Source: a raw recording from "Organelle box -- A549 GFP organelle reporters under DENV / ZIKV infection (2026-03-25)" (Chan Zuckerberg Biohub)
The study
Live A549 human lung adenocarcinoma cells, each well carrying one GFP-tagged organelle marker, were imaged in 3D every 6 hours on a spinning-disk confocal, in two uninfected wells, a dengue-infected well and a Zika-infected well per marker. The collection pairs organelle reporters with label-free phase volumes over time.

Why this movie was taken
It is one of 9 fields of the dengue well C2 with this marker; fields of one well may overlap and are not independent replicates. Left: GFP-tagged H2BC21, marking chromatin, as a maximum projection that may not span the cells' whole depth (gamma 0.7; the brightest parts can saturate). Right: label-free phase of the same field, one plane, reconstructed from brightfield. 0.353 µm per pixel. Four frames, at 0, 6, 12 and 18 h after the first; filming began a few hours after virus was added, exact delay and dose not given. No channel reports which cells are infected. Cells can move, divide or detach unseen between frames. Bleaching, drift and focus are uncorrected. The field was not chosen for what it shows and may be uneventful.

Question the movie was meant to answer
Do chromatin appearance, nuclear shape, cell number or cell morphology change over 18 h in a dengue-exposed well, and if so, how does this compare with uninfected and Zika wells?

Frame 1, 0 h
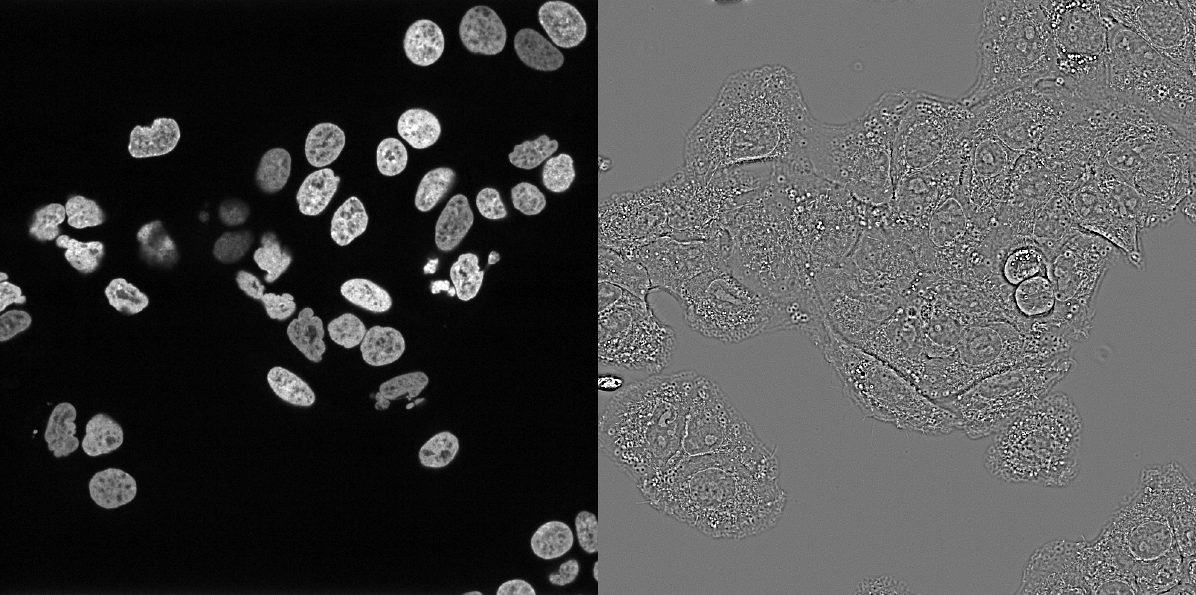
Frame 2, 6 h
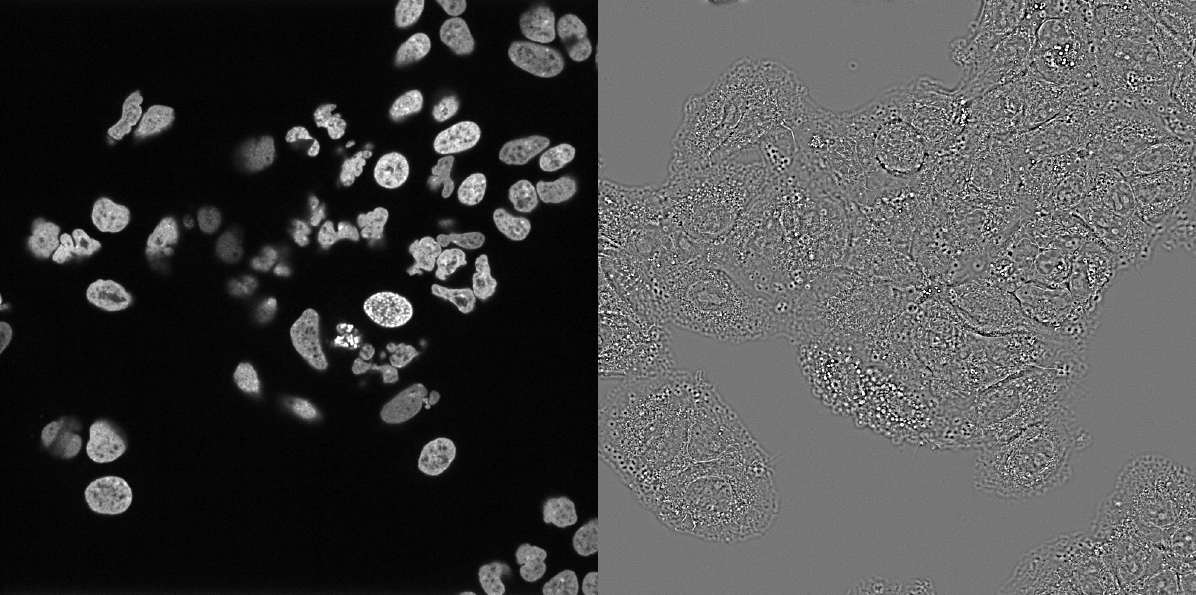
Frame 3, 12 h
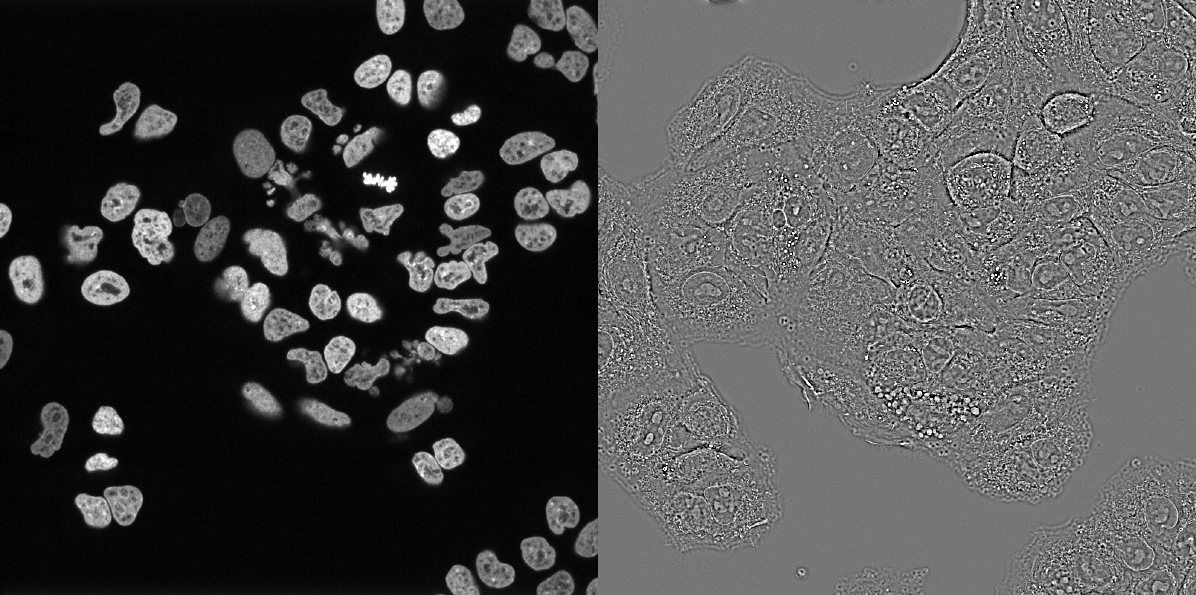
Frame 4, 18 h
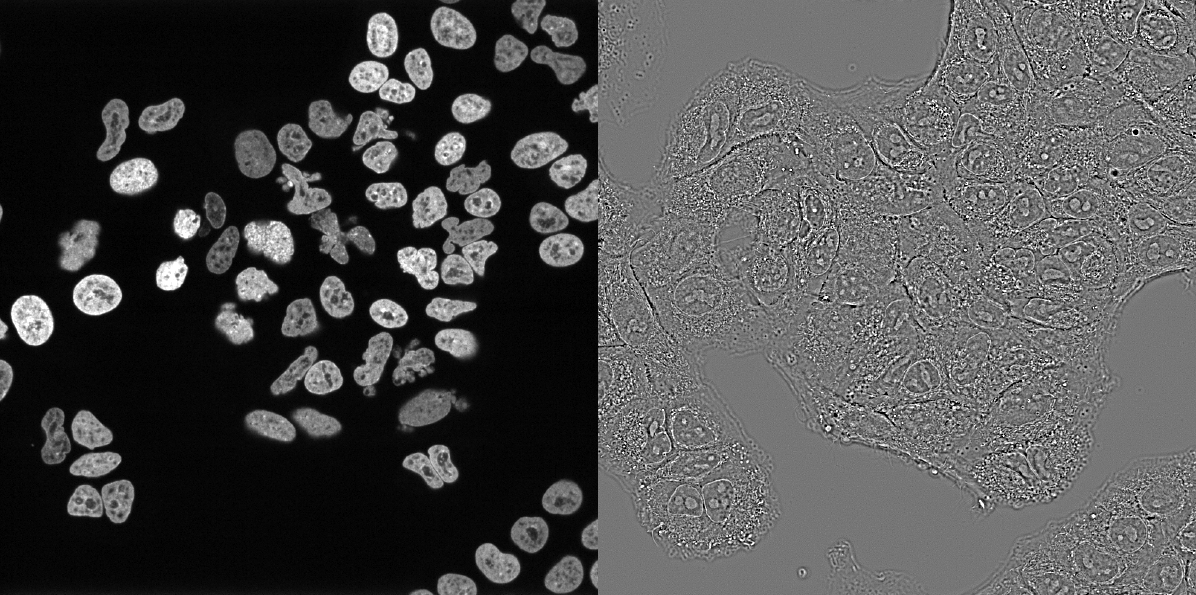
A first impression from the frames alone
A patch of lobed and multi-part nuclei appears together by 6 h and partly resolves by 18 h. Seen: mostly oval central nuclei at 0 h are replaced at 6 h by closely grouped lobed, dumbbell or fragmented ones, while nuclei in the upper part and at the edges stay largely oval. The notes' counts of indented outlines go from about a third to half and back to a third, and the second dengue field did not share the rise. Inference: the local grouping argues against a well-wide viral effect. It suggests a local cause, such as related cells inheriting faulty mitoses, or crowded cells sliding over one another and squeezing their nuclei. The blurred nuclei in this patch fit overlapping cells. Partial recovery would fit deformation better than permanent fragmentation. A focus shift at 6 h may exaggerate the change.

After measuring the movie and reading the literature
Patch of lobed nuclei probably follows local divisions
In one patch of one dengue-exposed field, lobed outlines rose from 2 of 17 to 18 of 29 in six hours, probably because neighbouring cells had just divided; a smaller patch of the same kind was seen in an uninfected field.

First, what is missing: no division in the patch was watched from start to end, because six hours pass between frames. The cause below is inferred.

The first reader saw something real. Lobed outlines in the central patch rise from 2 of 17 objects at 0 h to 18 of 29 at 6 h, then fall to 13 of 30 and 10 of 30. The rest of the field does not rise at 6 h (5 of 23 to 3 of 29). Focus is softer at 6 h, but 16 of 26 sharply edged objects are lobed.

Division fits best, at about 75%. After pieces of multi-part nuclei are regrouped by eye, the typical nucleus goes from 568 (or 504 with two small condensed masses) to 306 units of histone signal. Seven of nine proposed divisions end in lobed daughters and two in smooth ones. Two rounded cells with condensed chromatin at 0 h sit where a tight lobed group appears at 6 h.

Several measurements cut against a simple version. Signal is conserved within 20% in only three of seven link sets. One of three nuclei thought not to have divided becomes indented (0.96 to 0.90). The rest of the field also shrinks at 6 h without more lobing. Across the best window of each of 18 intervals, signal falls in eight and rises in ten, although it falls in all five largest rises. So division alone does not guarantee lobing; faulty mitosis or crowding of fresh daughters may be needed, and neither was tested.

It is not unique to dengue. In uninfected field 1_2, a window goes from 0 of 9 to 5 of 11 lobed at 12-18 h as median area falls from 186 to 127 µm²; the whole island is borderline (2 of 24 to 10 of 32, p=0.051). DENV4 and ZIKV1 have similar windows. These were selected for the largest rise, show existence rather than frequency, and none in an uninfected field is at 6 h in good focus.

The projection may miss part of the depth, and blur and saturation alter summed signal, so halving is not a DNA measurement. Projection is unlikely to invent the lobes, which persist at 12 and 18 h.

The nearest paper opened ties lobulation to passage through mitosis in progerin-expressing cells; another finds blebs mostly within 12 h of mitosis; a third says nuclei are round just after mitosis. What remains is a local cluster in one field, useful mainly as a warning to account for recent division before comparing nuclear shape between wells.

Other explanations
1) Crowding and sliding cells squeezing nuclei: about 15% as main cause; may act on fresh daughters too. For: denser surroundings go with lower solidity at 6 h (rho -0.31, p=0.016), not clearly at 12 or 18 h (p=0.16, 0.11); one presumed non-divider becomes indented. Against: does not explain near-halved GFP per regrouped nucleus; 2 of 3 presumed non-dividers stay smooth.
2) Focus or projection depth: about 5% as whole cause. For: sharpness falls at 6 h. Against: rise kept among sharp objects (16/26) and odd shapes persist at 12 and 18 h.
3) Faulty mitoses in related cells: a sub-cause compatible with the best explanation, not a competitor; about 40% that errors exceed ordinary irregularity of fresh daughters. It would explain why the rest of the field shrinks without lobing. Fragments persist to 18 h. Kinship and anaphase errors were not observed; multi-part nuclei also occur in uninfected2_2.
4) Dengue effect on mitosis or nuclei: about 4%. Against: local, and a similar patch and multi-part nuclei exist in uninfected wells. For: the strongest well-focused patch is in the dengue well, and infection of these cells is unknown.
5) Apoptosis: about 1%; nuclei persist and grow.

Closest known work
Nearest opened: PMC13327547 (passages). In U2OS cells expressing progerin, only cells that had passed mitosis showed folds and lobulations. Same: lobing tied to division. Different: progerin is the cause there, and fewer than 3% of cells without it were misshapen. Left as new here: only a spatial cluster in unperturbed-or-exposed A549 reporters, cause untested.
PMC13761373 (passages): nuclear blebs in mouse fibroblasts typically form within 12 h after mitosis; about half reach the next mitosis and half reabsorb. Small blebs, not whole-nucleus lobing.
PMC10308086 (passages): states nuclei are rounded immediately after mitosis and deform later; this goes against lobing as the usual early-G1 state.
Abstracts only: PMC7502055 (most etoposide-induced micronuclei persist in HeLa-H2B-GFP); PMC2289843 (multipolar mitoses in cancer cells); PMC5303270 and PMC5180086 (Zika and mitotic defects in other cells).

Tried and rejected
Tests needed but not possible here: 5-10 min imaging to see the divisions; full-depth stacks for DNA content and shape; lineage marker for kinship; infection marker; all 9 dengue and 16 uninfected fields for rates.
Pure focus artefact: rejected by the sharpness-filtered count. Fragmentation as the sole cause of the smaller size: rejected by regrouping pieces by eye from a check. Object-number growth as predictor: no relation. DENV6 window: set aside, sharpness 0.29 to 0.22 and GFP 388 to 99. Pooled lobed-versus-smooth GFP: lower in dengue (p=1e-6), not clearly in Zika (p=0.065) or uninfected (p=0.67), so no general G1 rule is shown. Uninfected1_2 island as a whole: 2/24 to 10/32, p=0.051, so that repeat is modest.

